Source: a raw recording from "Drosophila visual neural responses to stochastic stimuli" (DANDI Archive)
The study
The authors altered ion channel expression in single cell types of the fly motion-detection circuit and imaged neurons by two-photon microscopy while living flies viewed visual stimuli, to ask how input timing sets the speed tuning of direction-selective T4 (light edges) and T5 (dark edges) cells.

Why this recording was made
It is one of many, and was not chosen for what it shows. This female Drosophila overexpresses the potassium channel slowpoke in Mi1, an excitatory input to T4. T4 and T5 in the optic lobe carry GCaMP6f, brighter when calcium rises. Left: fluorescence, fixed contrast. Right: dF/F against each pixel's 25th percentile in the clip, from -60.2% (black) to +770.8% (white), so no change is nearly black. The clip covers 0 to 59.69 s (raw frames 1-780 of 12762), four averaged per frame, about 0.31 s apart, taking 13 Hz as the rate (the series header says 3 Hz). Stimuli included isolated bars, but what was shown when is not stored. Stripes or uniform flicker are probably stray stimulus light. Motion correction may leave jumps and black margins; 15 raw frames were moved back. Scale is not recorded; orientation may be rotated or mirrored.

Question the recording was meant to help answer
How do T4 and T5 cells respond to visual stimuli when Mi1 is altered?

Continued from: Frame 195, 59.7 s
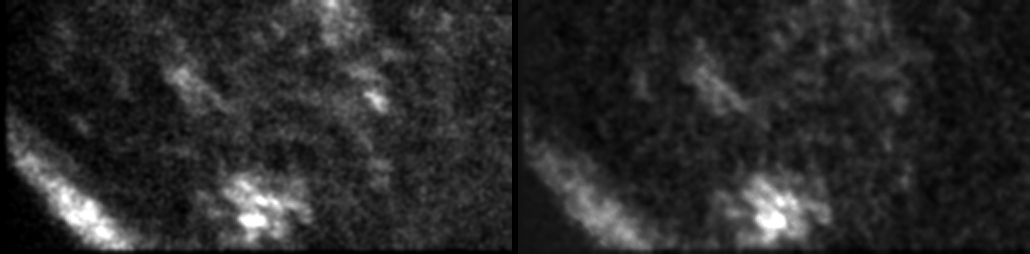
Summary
T4 and T5 compute the direction of light and dark edges, respectively, by combining inputs that differ in position and timing. In reconstructed tissue, Mi1 supplies about 35% of T4's input synapses (PMC5435463). Extra slowpoke probably repolarizes Mi1 sooner, but Mi1 was not imaged.

T4/T5 processes mostly rested at low calcium, broken by local responses. After a brief one at 0–2 s and silence until 9.2 s, larger episodes began at about 9.5, 23.5, 33, 48 and 58 s. They fall into two alternating patterns. At 9.5–13, 34–38 and 58–59.7 s, the edge band, a cluster and a patch responded in the same order. At 24–30 and 48–53 s, a chain of beads beside the band, groups farther away and then a central cluster responded while the band stayed almost silent. Each pattern returned after about 24 s. A far-side group responded separately at 15–17.5, 33.2–34.5 and 45.5–47 s. Image was lost at the margins at 48.6–49.8 s, but structures elsewhere kept their places. Calcium usually fell within one to two seconds after its local peak, probably through clearance once drive ended, with GCaMP6f adding its own delay.

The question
This movie answers the question partly. T4/T5 processes still produce strong, local, transient calcium responses in this fly, in separate groups amid quiet neuropil. The responses are very probably visual. Activity maps repeat after about 24 s (correlations 0.77, 0.81 and 0.58, against about zero between the two patterns). Population activity in five other flies filmed from the same starting point rises in the same five episodes. Those flies carry the same or a different manipulation, or are a genetic control, so the shared timing comes from the stimulus programme and not from one fly or genotype.

The movie does not show what slowpoke in Mi1 changes. This fly's peaks near 26, 36 and 49 s come about 1 s after those of the control, but two other slowpoke flies peak with the control, and the columns imaged differ. T4 cannot be told from T5, only one control fly was compared, and direction and speed tuning cannot be measured without the stimulus record.

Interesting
1. The edge band rises strongly in every episode of one pattern (10–13, 34–38, 58–59.7 s) and is silent at 24.0 and 48.3 s, while the bead chain beside it leads or joins the other. The alternation is secure; its cause is a guess. The two patterns may be stimuli of opposite direction or contrast, with the band holding one subtype, layer or cell class. T4- or T5-specific drivers and the stimulus record would test it.

2. In all three band responses the calcium peak starts at the same end and reaches the other in 1–3 s, and the patch spreads to its far flank as this happens. A stimulus crossing the retinotopic map in one direction would explain this. I am fairly confident of the order. Bars moving the opposite way should reverse or abolish it.

3. The curved connecting fibre fills to about fourfold its baseline at 33.8 s but to less than threefold at 15.7 s, although the far-side beads were at least as bright then. Stronger depolarization alone therefore does not explain it; a different subset of neurons, with axons in that fibre, was probably driven. This is tentative, because the group runs out of the image and saturates. Sparse labelling with a larger field would test it.

